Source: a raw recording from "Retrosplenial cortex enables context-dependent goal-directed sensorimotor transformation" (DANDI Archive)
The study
Thirsty head-fixed mice learn to lick for water within 1 s of a 3 ms whisker deflection, but only while one of two background noises plays. Licking after a tone is always rewarded. The authors ask how context changes the flow of cortical activity from sensation to movement.

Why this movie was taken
It is one of many sessions, a calcium-insensitive control, not chosen for what it shows. Awake mouse PB192 carries GFP (line inferred), so brightness changes reflect blood, movement or stray light, not calcium. Widefield view of the left dorsal cortex through the cleared skull; single cells are not resolved. One panel shows change from baseline (dF/F), -2.8% black to +4.6% white. Anterior is right, lateral up, midline along the bottom; the top right corner is outside the brain. The clip covers 0 to 29.85 s in 200 frames, each averaging 15 raw frames (0.15 s). Pixels 27.8 µm; smoothed, enlarged 2x, with no haemodynamic, motion or bleaching correction. Brown noise (whisker rewarded): whisker deflections at 2.9 s (first lick about 3.5 s, water) and 13.3 s (about 13.8 s, water); no-stimulus trial at 26.3 s, no lick response. Other movements are not listed.

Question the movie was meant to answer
Without a calcium signal, does brightness change around whisker stimuli and licking, and if so where and when?

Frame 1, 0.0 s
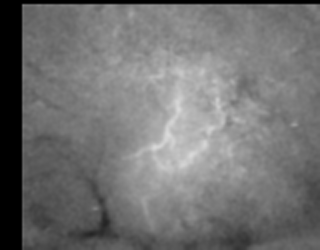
The system is the left dorsal cortex of an awake, head-fixed mouse, with GFP-filled cells lying beneath a network of pial arteries and veins. GFP fluorescence does not follow calcium, but haemoglobin absorbs both the excitation light and the emitted light, so the tissue dims when it holds more blood and brightens when it holds less. In other work, whisker deflection drives barrel cortex through brainstem and thalamus within tens of milliseconds, and licking engages motor areas. Active tissue then signals local arterioles to dilate, usually over about a second. Arousal and movement also change vessel tone across the cortex. The coming whisker deflections and licks will show how much of this blood response appears without a calcium signal.

No stimulus has been given yet, but the vasculature is already away from its baseline. Branching vessels over central cortex are brighter than baseline, within a diffusely brighter territory. They are probably arterial branches that are narrower now than on average, supplying tissue with slightly less blood. A vessel near the posterior midline is dark, perhaps a vein holding more blood as it drains toward the midline sinus. Small brain shifts could also add to such sharp vessel outlines. A single frame cannot show whether this tone is rising or falling.

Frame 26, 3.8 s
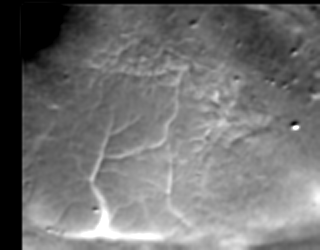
Within about 0.3 s of the whisker deflection, the mouse is probably already moving, and the cortex and its veins respond mechanically. Beforehand the vessels fluctuate rather than drift one way: the brain shifts briefly at 0.9 and 2.1 s, the central arteries dim by more than half by 2.3 s, and they are brightening again from about 2.5 s, before the deflection. By 3.15 s the midline vein, its tributaries and the midline sinus turn bright, small specks gain paired dark and bright edges, and the anterior-lateral margin darkens. The far posterior-lateral margin is black by 3.3 s, which suggests an obstruction or shadow more than blood. All this precedes the first lick (about 3.5 s). Paired edges indicate displacement, but the vein brightens along its whole width, which the brief shifts did not cause, so it may also hold less blood, perhaps squeezed as the brain presses on the skull. Loss of focus could add to this.

By 3.8 s, with licking under way, the vein and sinus stay bright and anterior medial cortex has brightened by about 2%, which would mimic motor activity in a calcium recording. No distinct barrel-cortex focus stands out.

A bright branch now joins the draining vein along a path slightly offset from the looping arteries, so a venous tributary probably runs beside them.

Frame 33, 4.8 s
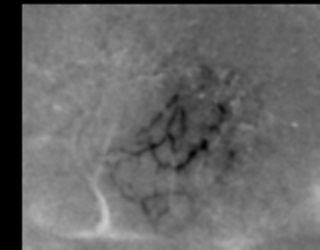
Central cortex is now filling with blood, probably because its pial arteries are dilating in response to activity. A looping, interconnected network darkens faintly at 4.2 s, is clear by 4.5 s and is strongest at 4.8 s, with the tissue between the branches dimming more weakly. The onset, about 1.3 s after the deflection, 0.7 s after the first lick and 1.1 s after movement became evident, suits neurovascular coupling. Filling is strongest centrally, but arousal can also act unevenly on the cortex, so whisker input, licking, other movement and arousal cannot be separated here.

Just before this, near 4.0 s, most of the cortex brightens, by about 2% even in posterior-lateral tissue. In other work, GFP also brightens by about 1% in visual cortex when mice start to run, before later blood-driven changes [PMC12119086]. The brightening here could come from expelled blood, displacement or changed light.

The mechanical response is a separate process. The posterior-lateral margin is black again at 4.5 s and clears by 4.8 s, when paired edges fade too, probably following the mouse's movements. The vein and sinus ease at 4.2 s, return at 4.5 s and are still clearly bright at 4.8 s, while the network keeps darkening throughout.

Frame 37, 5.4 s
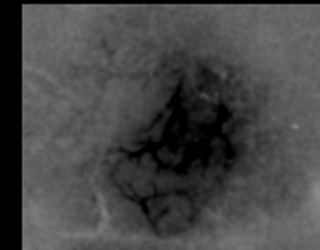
Arterial filling of the central cortex accelerates. The network deepens only modestly until 5.1 s, then sharply, and its main branches pass the display floor by 5.4 s, so their apparent merging and swelling cannot be read as true vessel diameter. Dilation probably continues along the interconnected arteries. The looping branches nearer the midline darken, fine side branches appear, and faint branches emerge in posterior-lateral cortex. Tissue between the vessels dims as well, suggesting that smaller vessels below the surface are also holding more blood.

This surge comes 2.2 to 2.5 s after the deflection. It may be the delayed peak of one response or a second drive from ongoing licking or arousal. Weaker dimming now reaches most of the visible cortex, so a widespread component seems to be joining the central one.

The posterior vein and sinus lose most of their brightness, probably as the mechanical disturbance ends and they refill. They do not darken like the arteries; in other work, veins distend more slowly.

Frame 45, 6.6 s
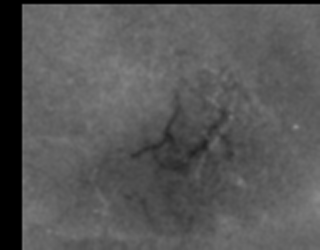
Blood filling in central cortex peaks and then reverses, probably because smooth muscle regains tone and narrows the dilated arteries. Up to 5.8 s, about 2.9 s after the deflection, dimming fills the tissue between branches and deepens over lateral cortex. This fits a late shared response that includes the small vessels, though the display floor hides its true depth. Clearing starts by 6.0 s and then runs at a fairly steady rate of about 3% per second in the tissue, with no pause at the peak. By 6.6 s two arterial trunks and a weakly dim medial territory remain, while the midline loops have nearly faded.

Such quick recovery suggests that the arteries actively regain tone, but a posture or pressure change could help expel blood. Bright streaks beside the anterior trunk may reflect slight displacement or a neighbouring vessel holding less blood.

The posterior vein is already back at baseline brightness from about 5.4 s. It stands out through 6.2 s mainly because the tissue around it has dimmed, so its mechanical disturbance is over before the arterial peak. It falls at most slightly below baseline, so no clear venous filling follows yet.

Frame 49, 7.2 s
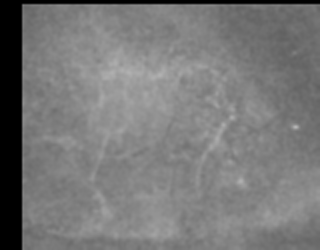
Central arteries finish narrowing, and brightness recovers across the cortex as excess blood leaves it. The posterior trunk shrinks to a faint trace while the anterior one disappears by about 7.0 s. By 7.2 s central arteries and the tissue between them are still dimmer than just before the deflection, so central cortex has recovered only part of the way and shows no overshoot. Posterior-lateral cortex around the barrel field does pass its earlier level, though only slightly, and anterior medial cortex more clearly, whereas anterior-lateral cortex changes little. Returning arterial tone probably dominates in the centre. Elsewhere a pressure or posture change, or altered light, could contribute.

The bright streak beside the anterior trunk becomes a continuous line and outlasts its dark neighbour. That supports a separate vessel holding less blood, perhaps a vein, and weakens the displacement explanation.

From 6.8 s the posterior vein and its lateral continuation brighten, but the tissue beside them brightens equally, so this is mostly the shared rise rather than a new squeeze. The veins show no delayed filling. Without calcium, this widespread recovery could pass for late activation.

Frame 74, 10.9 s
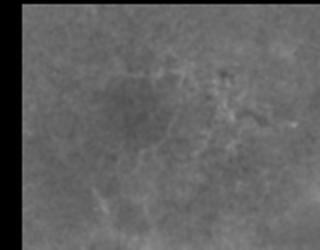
The cortex passes through repeated brief shifts and small swings in blood content, with no listed stimulus. At 7.8, 9.1, 9.9 and 10.6 s vessels and specks gain paired bright and dark edges for about 0.15 s, so the brain has probably moved each time. The edges are reversed relative to those during the trial, so the brain shifts the other way. The dark arterial loop at 7.8 s is therefore not good evidence of a second dilation, and it is gone by 8.4 s. None of these shifts brightens the posterior vein strongly, and none is followed by a dark arterial network.

The widespread brightness does not last. It falls to near baseline by about 8.0 s, starting before the 7.8 s shift, then recovers to peaks near 8.9 and 9.8 s and falls again. The posterior vein stays mildly bright until about 10 s. By 10.9 s a rounded patch of posterior-central cortex dims slightly more than its surroundings, while the looping trunk beside it stays slightly brighter. Here filling is clearer in tissue than in pial arteries, suggesting local dilation of small vessels below the surface. Spontaneous activity or unlisted whisking could drive it, and slow vascular oscillation is an alternative. The patch probably overlaps barrel cortex, but it precedes the next deflection by over 2 s.

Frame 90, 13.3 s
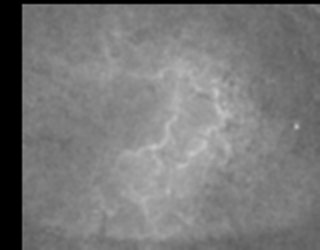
Central pial arteries hold somewhat less blood than the surrounding cortex as the second whisker trial begins, probably because their smooth muscle has constricted, though less than at the opening. The looping trunks brighten by 11.4 s and still stand out as all of the tissue dims at 12.6 to 12.9 s. The posterior-central patch remains relatively blood-rich until 12.9 s, so small-vessel filling there persists while the arteries beside it stay narrow.

A faster process is superimposed. The posterior vein is bright at 12.2 s but darker than its surroundings at 11.7 and 12.9 s, reversals more like pressure or position changes than vessel tone. A straight dark line beside the anterior trunk at 12.6 to 12.9 s does not follow the artery's bends, favouring a separate vein that briefly fills, though displacement may contribute.

From about 13.0 s central cortex and its arteries brighten, steeply by 13.3 s, while only the anterior-lateral margin dims slightly. Because the rise begins before the deflection, the deflection cannot have started it; vascular fluctuation or movement already under way is likelier. The first trial was also preceded by such a rise. The midline sinus brightens with the rest of the cortex.

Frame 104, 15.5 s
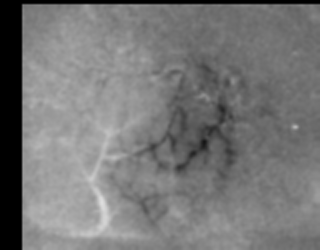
The second rewarded trial repeats the two-stage sequence of the first: a fast mechanical disturbance, then arterial filling. By 13.5 s, before the first lick, the posterior vein and midline sinus brighten and specks gain paired edges, so the brain has probably shifted as the mouse moves, and the veins may be squeezed. Both effects are strong by 13.7 s and the movement continues to about 15.2 s. Posterior-lateral cortex is black from 13.8 to 14.3 s, clears by about 14.5 s and blackens again for one frame at 14.8 s, too abrupt for blood filling; changed illumination or an obstruction is likelier. As it clears, most of the cortex brightens by 2% or more, especially posterior-laterally. In other work GFP also brightens at the start of running [PMC12119086], so expelled blood is possible, although displacement and light may add to it.

Beneath this, central arteries reverse from constricted to dilated. Loops nearer the midline darken faintly at 14.7 s and clearly by 15.0 s, and the wider network follows by 15.5 s. This onset, about 1.4 s after the deflection and 1.2 s after movement became evident, reproduces the first trial and supports neurovascular coupling, though whisker input, movement and licking remain inseparable.

The posterior central branch stays bright near the vein but darkens farther away, fitting an adjacent artery and vein.

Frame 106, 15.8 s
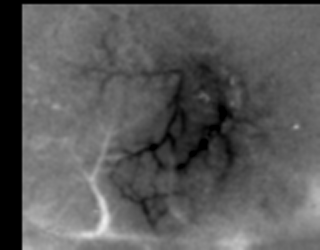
Arterial filling accelerates and spreads outward from central cortex, probably as dilation travels along connected pial arteries. The central loops deepen by 15.6 s. By 15.8 s the trunks approach or reach the display floor, so their beaded swellings are not reliable diameters, and a lateral branch running toward posterior cortex turns continuously dark. In other work, endothelial cells conduct dilation along arteries, but simultaneous dilation of different strength could look similar. Dimming between the branches suggests small vessels are filling too.

This surge, about 2.5 s after the deflection, matches the first trial's timing. That favours a reproducible vascular response over chance vessel drift, but not whisker input over licking.

Beside the posterior vein, the dark branch now forks around a bright tributary, making separate artery and vein the likely reading. The vein stays bright and the sinus and anterior medial margin brighten again at 15.8 s, so pressure or movement probably still affects them while the arteries fill.

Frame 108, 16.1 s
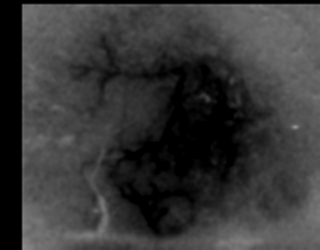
Blood now fills the tissue between the central arteries, probably because penetrating arterioles below have dilated too and flow into the capillaries has risen. In other work dilation usually spreads upstream, from deeper arterioles to pial arteries [PMC7481125], so the arteries probably darken first here because surface vessels cast the strongest shadows, not because dilation starts there. By 15.9 s the gaps between the two main trunks fall toward the display floor, and by 16.1 s they have largely merged with the trunks, hiding the response's true depth. Filling is uneven: tissue on the posterior side of the posterior trunk dims less and keeps a sharp border, so this is probably a regional supply response with only a weaker widespread component. Anterior-lateral cortex changes least.

The lateral artery darkens along its terminal branches, and fine twigs appear beside the posterior vein, consistent with dilation reaching downstream vessels. This comes 2.6 to 2.8 s after the deflection, close to the first trial's tissue filling.

The vein and midline sinus return to about baseline by 16.1 s but stay brighter than their surroundings. Subsiding pressure, venous refilling and overlying tissue dimming could all contribute.

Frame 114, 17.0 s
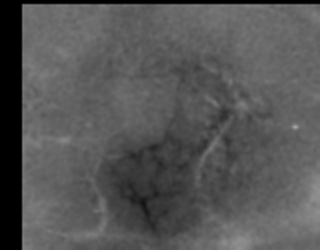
Central cortex reverses its blood filling, probably because arterial smooth muscle regains tone and flow into the small vessels falls. Filling holds near its peak until about 16.5 s, a plateau also visible in posterior cortex above the display floor, then clears fastest between 16.5 and 16.8 s. The first trial began clearing as soon as it peaked and did so more gradually, yet central cortex regains baseline about 4 s after the deflection in both. This repeated end point favours an organised vascular response, although a pressure or posture change repeated in each trial could also help expel blood.

Recovery runs from lateral to medial. The lateral artery fades first, and tissue between the trunks clears enough by 16.6 s to reveal narrow arteries again, while the loops near the midline still hold excess blood at 17.0 s. In the first trial those loops faded before the trunks, so the end point repeats better than the spatial order.

A straight vessel beside the anterior trunk emerges bright from 16.5 s and strengthens as the artery fades. Its return supports a separate vein holding less blood. The posterior vein dips to a little below baseline at 16.4 to 16.7 s along with the tissue around it, so again no distinct delayed venous filling appears.

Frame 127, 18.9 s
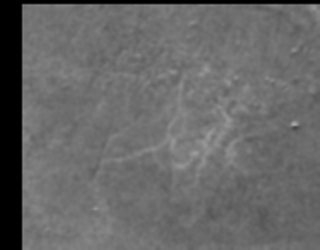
The last excess blood drains from medial cortex, and the central arteries then probably regain their usual tone. The territory lightens most between 17.0 and 17.2 s, while the trunk nearest the midline stays faintly dark until 17.6 s, completing the lateral-to-medial recovery. Posterior-lateral tissue brightens only mildly, less than in the first trial, before most of the cortex settles near baseline by 18.3 s, much as it was just before this trial. Wide brightening is therefore not a fixed part of the recovery.

At 18.6 s, specks and vessels abruptly gain paired edges, reversed relative to those in the trials, so the brain has probably shifted the other way as the mouse moved. This sharpens the arterial outlines, but some loops were already faintly bright at 18.3 s and brighten across their width by 18.9 s, favouring real narrowing in addition to displacement. They reach about the brightness they had just before the second deflection, still well short of the opening state.

The anterior vein loses its brightness by 17.6 s and leaves only a brief, faint dark trace at 18.0 s, while the posterior vein and sinus fade by 18.3 s. Sustained venous filling still does not appear.

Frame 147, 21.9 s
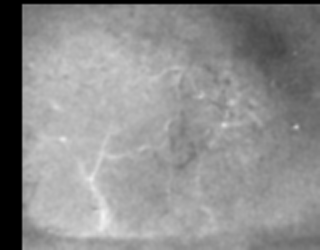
The mouse probably makes a large spontaneous movement, and the cortex and veins respond mechanically without any listed whisker stimulus. Before it, arterial tone settles: the constricted trunks fade and tissue is near baseline by 20.4 s, apart from another brief shift at 19.8 s. From about 20.6 s specks and vessels gain strong paired edges, in the same direction as in the trials and for about a second, while the posterior vein, its tributaries and the midline sinus turn bright, as in both trials. Movement alone therefore probably suffices for this venous pattern.

The far posterior-lateral margin darkens at 20.9 s, partly clears, blackens again with a sharp border at 21.5 s and is clear by 21.8 s, favouring an obstruction, perhaps a body part, over blood. As displacement eases, most tissue brightens, especially posterior-laterally; compression may expel blood, but changed or reflected light is equally plausible.

Against this brightening, central loops nearer the midline begin to darken at 21.5 s and form a clear arc by 21.9 s. They probably start to dilate about a second after movement onset, as after movement onset in the trials, suggesting that movement contributes to the trial responses.

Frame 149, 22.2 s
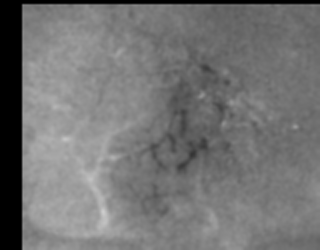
Central pial arteries now dilate as a connected network, probably because the movement that began near 20.6 s, or the arousal that came with it, relaxed their smooth muscle. The arc near the midline deepens at 22.1 s. By 22.2 s the loops, both trunks and fine branches toward the midline are dark across their width, without matching bright edges, which favours blood filling over displacement. The medial-first order resembles the second rewarded trial, and the network becomes clear about 1.5 s after movement began, as it did in both trials when timed from movement. A listed whisker deflection is therefore not needed for this response, although unlisted licking or whisking could contribute.

The posterior central branch turns dark next to the loops but stays bright near the vein, again fitting an adjacent artery and vein. Tissue between the loops dims weakly, so small vessels may be starting to fill.

The posterior vein and sinus fade, though both remain bright, as the dark anterior-lateral patch disappears within 0.3 s. The mechanical or lighting disturbance is probably subsiding, which may also explain some of the widespread tissue dimming.

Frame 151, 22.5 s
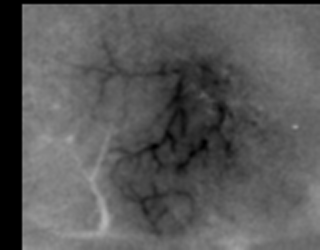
Arterial filling surges through central cortex and reaches the outer branches, probably as smooth muscle relaxes across the connected pial network. The central loops and trunks deepen first. The lateral artery then appears faintly along much of its length at 22.4 s and is dark into its terminal branches by 22.5 s, while a separate set of loops near the midline fills too. With no clear advancing front at this frame rate, fast conducted dilation cannot be told from near-simultaneous relaxation.

This surge repeats the trial pattern without a listed whisker deflection, strengthening the case that movement or arousal can recruit the whole network. It comes about 1.8 to 2.0 s after movement became evident. Timed the same way, from movement rather than from the deflection, the trial surges came about 2.1 to 2.3 s after onset, so the intervals are similar.

Tissue between the arteries dims more weakly, consistent with small vessels beginning to fill. Paired edges are gone, so displacement explains little of this. The main posterior vein stays bright, but its tributary toward central cortex largely disappears, perhaps refilling or masked by darkening tissue.

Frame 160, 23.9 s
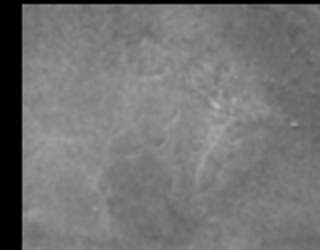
Central cortex completes the same fill-and-clear cycle as in the rewarded trials, now without a listed whisker deflection, though the filling is shallower and barely reaches the display floor. Blood fills the tissue between the pial arteries by 22.8 s, probably through penetrating arterioles into capillaries. A rounded territory between the lateral artery and the posterior trunk again fills less, suggesting regional differences in supply or demand.

The arteries then probably constrict. The lateral artery fades early, central cortex clears steadily from about 22.9 s, and arterial outlines nearly vanish by 23.4 s while medial tissue remains blood-rich, so small vessels there seem to empty last. Filling peaks about 2.2 s after movement became evident, compared with 2.6 to 3.0 s after movement in the trials. Because this movement was shorter, the earlier, smaller peak may reflect its duration; with three cycles, an added effect of whisker input or licking remains possible.

At 23.6 s paired edges return, reversed relative to the large movement, as the brain probably shifts again, so arterial outlines no longer show tone reliably. The fastest brightening of the whole recovery follows, by 23.9 s, so this movement probably adds to it. The anterior vein is bright again and the posterior vein falls to about baseline before brightening with the rest, with no delayed venous filling.

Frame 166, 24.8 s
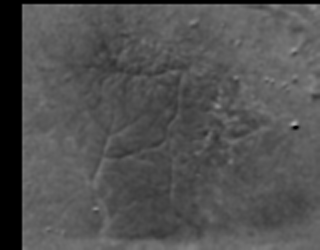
The central arteries briefly hold less blood than before the large movement, then blood returns to central cortex. The looping trunk is bright along much of its width by 24.0 s, about 1% brighter than before the movement near 20.6 s, and tissue brightens around it, so small vessels probably empty too. Tissue between the loops and the midline stays blood-richer, again lagging in recovery. Unlike the first rewarded trial, where central arteries recovered only part of the way, this is a true overshoot, but it lasts only about half a second and falls short of the opening state.

From 24.3 to 24.6 s the tissue dims broadly while the arteries and anterior vein merge into it, without a clear dark arterial network. Small-vessel filling about a second after the 23.6 s shift is plausible, but pressure or lighting could also contribute. The posterior vein brightens and dims with the tissue around it, so it shows no separate response.

At 24.8 s sharp paired edges appear on vessels and specks, so the mouse has probably moved and shifted the brain again, in the same reversed direction as at 23.6 s. The dark arterial lines therefore do not establish a new dilation, and this movement precedes the no-stimulus trial. The tissue was already dimming before it.

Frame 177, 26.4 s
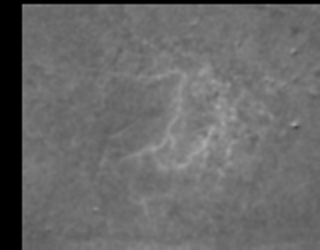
Central pial arteries regain a low-blood state and keep it, probably through sustained smooth muscle tone, as the no-stimulus trial begins. The looping trunks are faintly bright at 25.1 s, clear by 25.4 s, and still bright across their width at 26.4 s when paired edges are weak, so displacement alone cannot explain them.

The movement at 24.8 s is not followed by a dark arterial network over the next 1.6 s, unlike the larger one near 20.6 s. It lasted about 0.3 s and shifted the brain the other way, like the earlier brief shifts, none of which was clearly followed by an arterial network. Duration, kind of movement, accompanying arousal or the vessels' recent activity may decide whether dilation follows.

The broad dimming that began at 24.3 s, before this movement, is deepest near 24.9 s and clears by 25.4 s while the arteries stay brighter than the tissue. Central cortex dims by more than 2% and clears about as fast as after the trials, so its quick end does not exclude blood. A weak small-vessel response to the 23.6 s shift remains possible, as do pressure and lighting. A weaker posterior-lateral dip at 26.1 s also clears within 0.3 s. The posterior vein loses its brightness by 24.8 s. At 26.4 s it is too early to judge any trial response.

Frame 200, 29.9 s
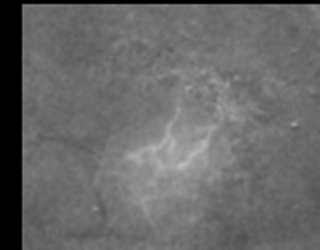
Central cortex settles into a low-blood state, probably because arterial smooth muscle stays contracted while the mouse is relatively quiet. The medial loops stay bright for the 3.5 s after the no-stimulus trial begins, although the lateral artery fades toward baseline by 27.6 s. Tissue around the loops brightens gradually until about 29.3 s and then eases slightly, suggesting that small vessels lose blood after their feeding arteries narrow. No dark arterial network forms over a period that includes both the onset and peak of the earlier responses. This single trial supports stimulus, licking or movement as the trigger, rather than trial timing alone. A brief shift at 29.6 s, reversed like the earlier brief ones, shows that the mouse does still move, and the clip ends too soon to show any response to it.

The posterior vein is darker than its surroundings from about 26.7 s to the end. It deepens abruptly with the midline sinus and anterior medial margin at 27.6 s, then eases within about 0.3 s. The vein probably holds more blood in this quiet state, while the brief step favours a pressure or posture change over delayed drainage from the last dilation.

This pattern closely resembles the opening state, so bright arteries with a dark vein may be the quiet resting condition. Without calcium, blood and movement still produced structured, behaviour-linked signals.

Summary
Haemoglobin in blood vessels screens the GFP light, so cortex dims as it fills with blood. At rest (0.0 s), central pial arteries were brighter than usual, probably relatively constricted, and the posterior vein was dark. After each rewarded deflection (2.9 and 13.3 s), a fast mechanical change came first: specks shifted and the posterior vein and midline sinus brightened, probably as the brain moved and veins emptied. Much of the cortex then brightened briefly. Arteries darkened from about 4.2 and 14.7 s. Blood filled the tissue between them, peaking near 5.9 and 16.1 to 16.5 s, probably through penetrating arterioles and capillaries. It cleared over about a second, probably as smooth muscle regained tone, and central cortex regained baseline about 4 s after each deflection without passing its earlier low-blood level. A movement from 20.6 s, without a listed deflection, was followed by the same cycle in shallower form, filling from 21.5 s, peaking near 22.7 s and clearing by about 23.7 s. After the no-stimulus trial (26.3 s) no filling appeared, and the arteries stayed bright to 29.9 s, resembling the opening.

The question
Yes: brightness changes strongly without a calcium signal, but the movie answers only partly, because it cannot assign the cause. Fast changes appear within about 0.2 to 0.4 s of each deflection, before the first lick, along the posterior vein, sinus and margins (3.15 and 13.5 s). Central cortex was already brightening before each deflection, so not all early change is evoked. Slower dimming of central arteries and tissue begins about 1.3 to 1.4 s after deflection, peaks near 3 s and clears by about 4 s. No distinct barrel-cortex focus appears. Timed from movement, the two trials and the 20.6 s event agree well: dilation starts about 1 s later and peaks 2.1 to 3.0 s later. A listed deflection is therefore unnecessary, though unlisted licking remains possible. In a control recording from another mouse, a deflection without a lick response, but with movement, was also followed by a dark arterial network after about 1.4 s, so licking is not essential. With so few trials, whisker input, movement, reward and arousal cannot be separated.

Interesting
1. Only sustained movement was followed by arterial filling. Three movements lasting 1.0 to 1.8 s (3.15, 13.5 and 20.6 s) recruited it. Brief shifts of 0.3 s or less, which displaced the brain the other way, were not clearly followed by a dark arterial network (for example 9.9 and 24.8 s), although weaker tissue dimming followed some. Other work finds that even brief body movements can change blood volume [PMC8802326]. Duration, kind of movement or arousal may set the size. Confidence is moderate in the difference, low in its cause. Face, body and pupil video across many spontaneous movements, with adrenergic blockade, could test this.

2. Filling is regional. Tissue between the lateral artery and posterior trunk dims less, with a sharp border (16.1 s, again at 22.8 s). It may have a separate supply or weaker demand. Confidence is fairly high in the pattern, low in the cause. Angiography, atlas registration and two-photon arteriole diameters could distinguish these.

3. The posterior vein and sinus brighten strongly with sustained movement, before arteries dilate, and show no clear delayed filling. In other work the large draining veins near the midline also lose haemoglobin at running onset, before arterial filling, and rising intracranial pressure is one proposed cause [PMC11931294]. Brief shifts lacked this strong brightening, so sideways displacement alone does not explain it. Confidence is moderate; focus and lighting may contribute. Motion-corrected two-wavelength reflectance imaging, with vein diameter and intracranial pressure, could test it.

